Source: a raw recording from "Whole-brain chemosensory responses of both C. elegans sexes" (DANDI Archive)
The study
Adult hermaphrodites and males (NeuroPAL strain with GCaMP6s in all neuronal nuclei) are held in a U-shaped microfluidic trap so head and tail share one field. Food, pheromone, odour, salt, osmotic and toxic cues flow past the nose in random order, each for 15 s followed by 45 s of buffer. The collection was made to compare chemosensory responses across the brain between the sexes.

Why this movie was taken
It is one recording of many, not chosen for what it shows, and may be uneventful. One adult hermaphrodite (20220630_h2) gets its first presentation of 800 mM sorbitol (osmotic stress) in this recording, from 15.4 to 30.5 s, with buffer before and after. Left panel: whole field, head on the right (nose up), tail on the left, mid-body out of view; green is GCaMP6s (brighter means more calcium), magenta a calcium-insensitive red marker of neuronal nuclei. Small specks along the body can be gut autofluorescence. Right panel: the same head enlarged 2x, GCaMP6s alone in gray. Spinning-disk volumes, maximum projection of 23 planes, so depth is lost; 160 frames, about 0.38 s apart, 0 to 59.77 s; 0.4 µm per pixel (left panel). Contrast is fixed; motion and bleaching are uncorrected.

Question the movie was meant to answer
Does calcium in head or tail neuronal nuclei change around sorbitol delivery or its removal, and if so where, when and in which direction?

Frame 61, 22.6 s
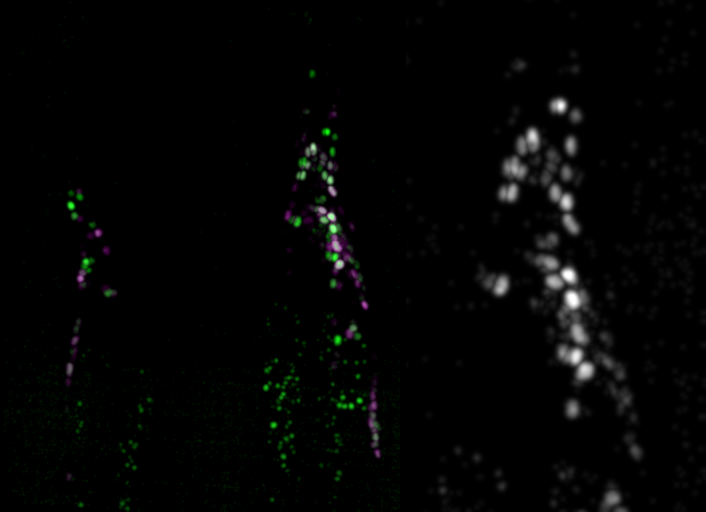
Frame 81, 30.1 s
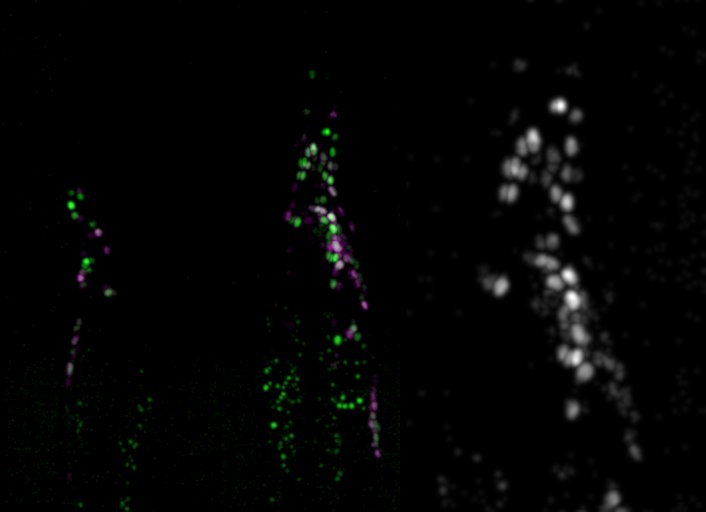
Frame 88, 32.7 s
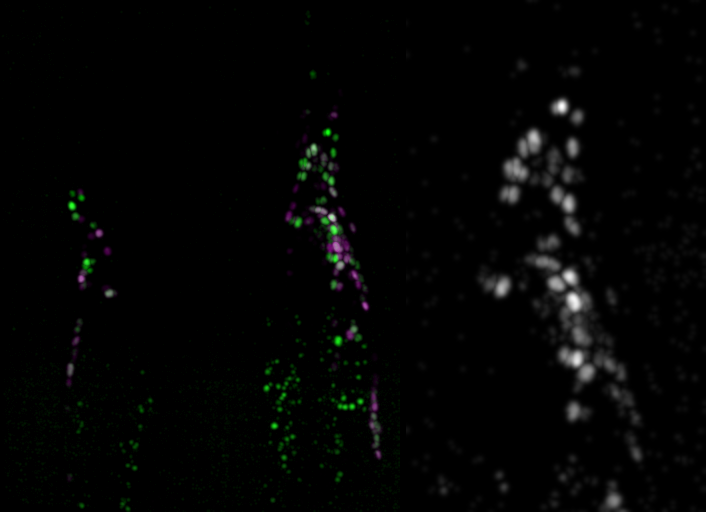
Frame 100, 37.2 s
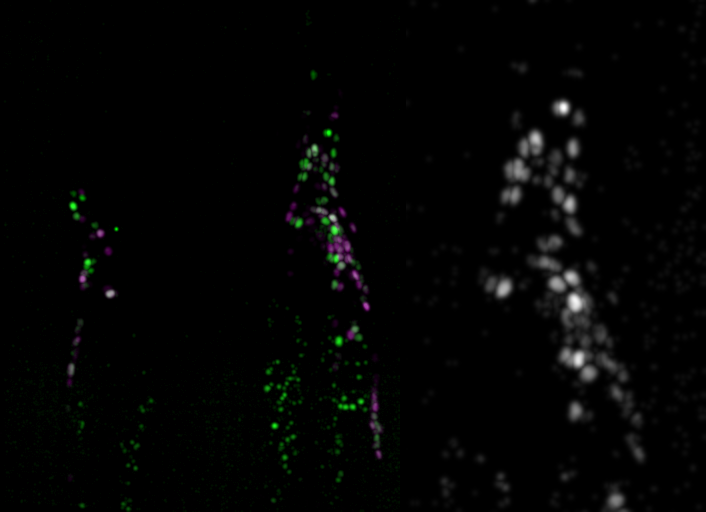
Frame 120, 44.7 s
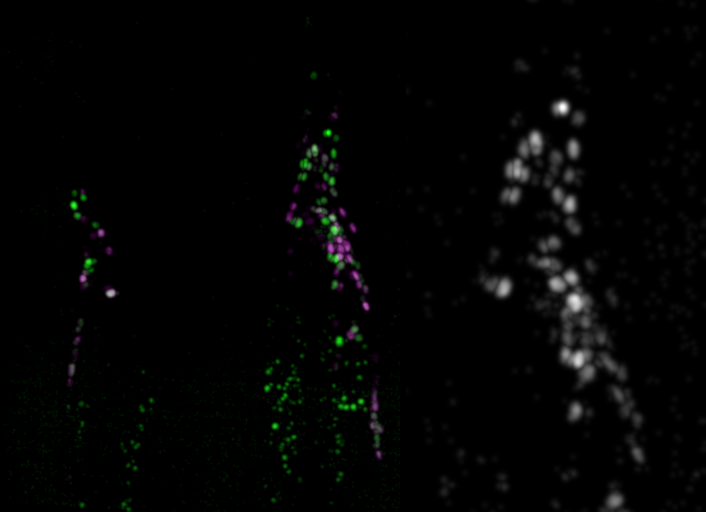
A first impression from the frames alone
A flank neuron goes dark during sorbitol, recovers on removal and settles above its starting level. Seen: it falls from about 16 s, is nearly dark by 21 s, begins to recover at 31.5-32 s, is half-way back by about 33.7 s, and stays slightly above its pre-stimulus level through at least 52.3 s. Inference: this is either an OFF sensory cell suppressed by the cue or a cell inhibited by the circuit. The lasting overshoot suggests an after-effect rather than simple relief. The mid-ganglion cells that fall with the network state follow a different time course, so this is not just that state.

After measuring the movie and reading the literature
One head neuron dims during a sorbitol pulse
In this worm one of 58 bright head nuclei loses most of its calcium signal about half a second after concentrated sorbitol reaches the nose and regains it soon after the wash; one of three other sorbitol-treated worms shows an equally clear case, and neither of two odour-treated worms does.

What could not be tested comes first: the cell is unnamed, the clip holds one trial, and no buffer-to-buffer switch was available. What is seen is that 1 of 58 bright head nuclei loses most of its calcium signal during the sorbitol pulse. It is steady before the cue, starts to fall about 0.6 s after the recorded onset, loses 75-80% of its signal, and starts to rise about 0.7-0.8 s after removal. The first reader's timing was right.

The raw data were reduced to a maximum projection with fixed contrast and gamma. A brighter overlapping cell can hide a nucleus in such a projection, but here the spot goes dark, and a depth shift within the stack would not remove it. The head did not move at onset, a file neighbour stayed flat and total head brightness did not step. The excerpt is 60 s, so chance coincidence was judged by sliding the window: no equal dip appeared elsewhere, although weaker dips are common by chance.

Network state is not a sufficient account: state-following cells fell before the cue, when this nucleus was flat. But two network components explain 74% of the trace against 89% for a stimulus curve, and these overlap, so it is not excluded.

The overshoot should not be read as an after-effect of this cell. It is 31% in the cleaner channel, is declining, is matched by about 8% of nuclei in green, and is absent in similarly placed cells of two other sorbitol worms.

Repetition is modest. By one common score, 2 of 4 sorbitol worms and 0 of 2 isoamyl worms have a clear dip. A third sorbitol worm has a cell that falls but hardly recovers, and the only male has none. Two odour worms are too few to show osmotic specificity, and one male shows nothing about sex.

The favoured reading is an OFF-type cell inhibited by the cue. Inhibition by the neighbouring sorbitol-activated nucleus is disfavoured: that nucleus begins to rise about 0.8 s after this one begins to fall, although nuclear calcium timing is indirect. Published recordings show OFF cells of this shape with food, and weaker ones with plain buffer switches, so a flow component is open. Tonic chemosensory cells inhibited by cues are long known.

A caution for reuse: the magenta channel called calcium-insensitive follows calcium and should not be used for ratios or as a motion control. The source paper could not be opened and probably reports sorbitol responses by named neuron (inference). Next: NeuroPAL identity, later sorbitol trials in the same raw file, buffer switches.

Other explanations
(1) Valve/flow response (about 15%). For: buffer-to-buffer switches drive OFF cells 'more weakly but similarly' in print; some nuclei in isoamyl movies also fall in the window. Against: 0 of 2 isoamyl worms pass the 0.3 score, and weak odour itself inhibits AWC. No buffer-only movie. (2) Network state coinciding with the pulse (about 12%). For: 74% of variance from two components, r = 0.71 between the stimulus curve and PC1; chance dips are frequent at low scores. Against: state cells fell at 3-10 s while this one stayed flat until 16 s; no equal dip at other shifts. (3) Motion, focus, projection or display (about 3%). Against: see details. (4) Sub-case of mechanism: inhibition by the sorbitol-activated neighbour. Published antagonism makes it plausible. Tested and against: the neighbour begins to rise 1.34 +/- 0.08 s after onset, about 0.8 s AFTER this nucleus begins to fall (0.57 +/- 0.07 s); at removal the neighbour's fall (0.37 +/- 0.17 s) is about as early as this cell's rise (0.69 +/- 0.05 s). Nuclear GCaMP onset fits are indirect and another, unseen activated cell could act.

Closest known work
Nearest: PMC13661047 (opened): whole-head GCaMP6s with bacterial pulses; OFF sensory cluster falls on stimulus, rises on removal, and does so more weakly with buffer-to-buffer switches. Same: shape and method. Differs: food, not sorbitol. PMC6894930 (opened): AWC and ASK inhibited by diacetyl, AWC by isoamyl alcohol from 0.9 uM. Same: tonic cell suppressed by a cue. Differs: attractive odours. PMC10050701 (opened by passages): hyperosmolality excites ASH, ADL, RIM, RIC, AIY; ASH via RIM dampens ADL. Differs: no fall below rest in the passages read. PMC5931959 (opened by passages): ASH antagonises ASI with 2 M NaCl. Differs: reduced activation, not a fall from rest. PMC12803089 (passages): AVK feedback, no osmotic inhibition in them. Left as new: only that an unnamed head nucleus does this with sorbitol, in 2 of 4 worms.

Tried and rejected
My first draft said 5 of 5 movies contain a dip and that isoamyl alcohol gives similar ones: withdrawn, since by one common score only 2 of 4 sorbitol and 0 of 2 isoamyl worms have a clear dip. Inhibition by the activated neighbour: tested by onset order and disfavoured. Magenta as calcium-free reference: rejected; cross-talk versus channel order not settled. My early magenta scaling used 255 instead of the true ceiling 165, so magenta values of a check are understated; corrected from a check. Lasting cell-specific after-effect: rejected. Naming the cell from position (AWC, ASI, AVK, AIY): abandoned. Exponential fits of slow recoveries gave unusable constants in several nuclei. Dim nuclei (233,317) and (238,320) not pursued.

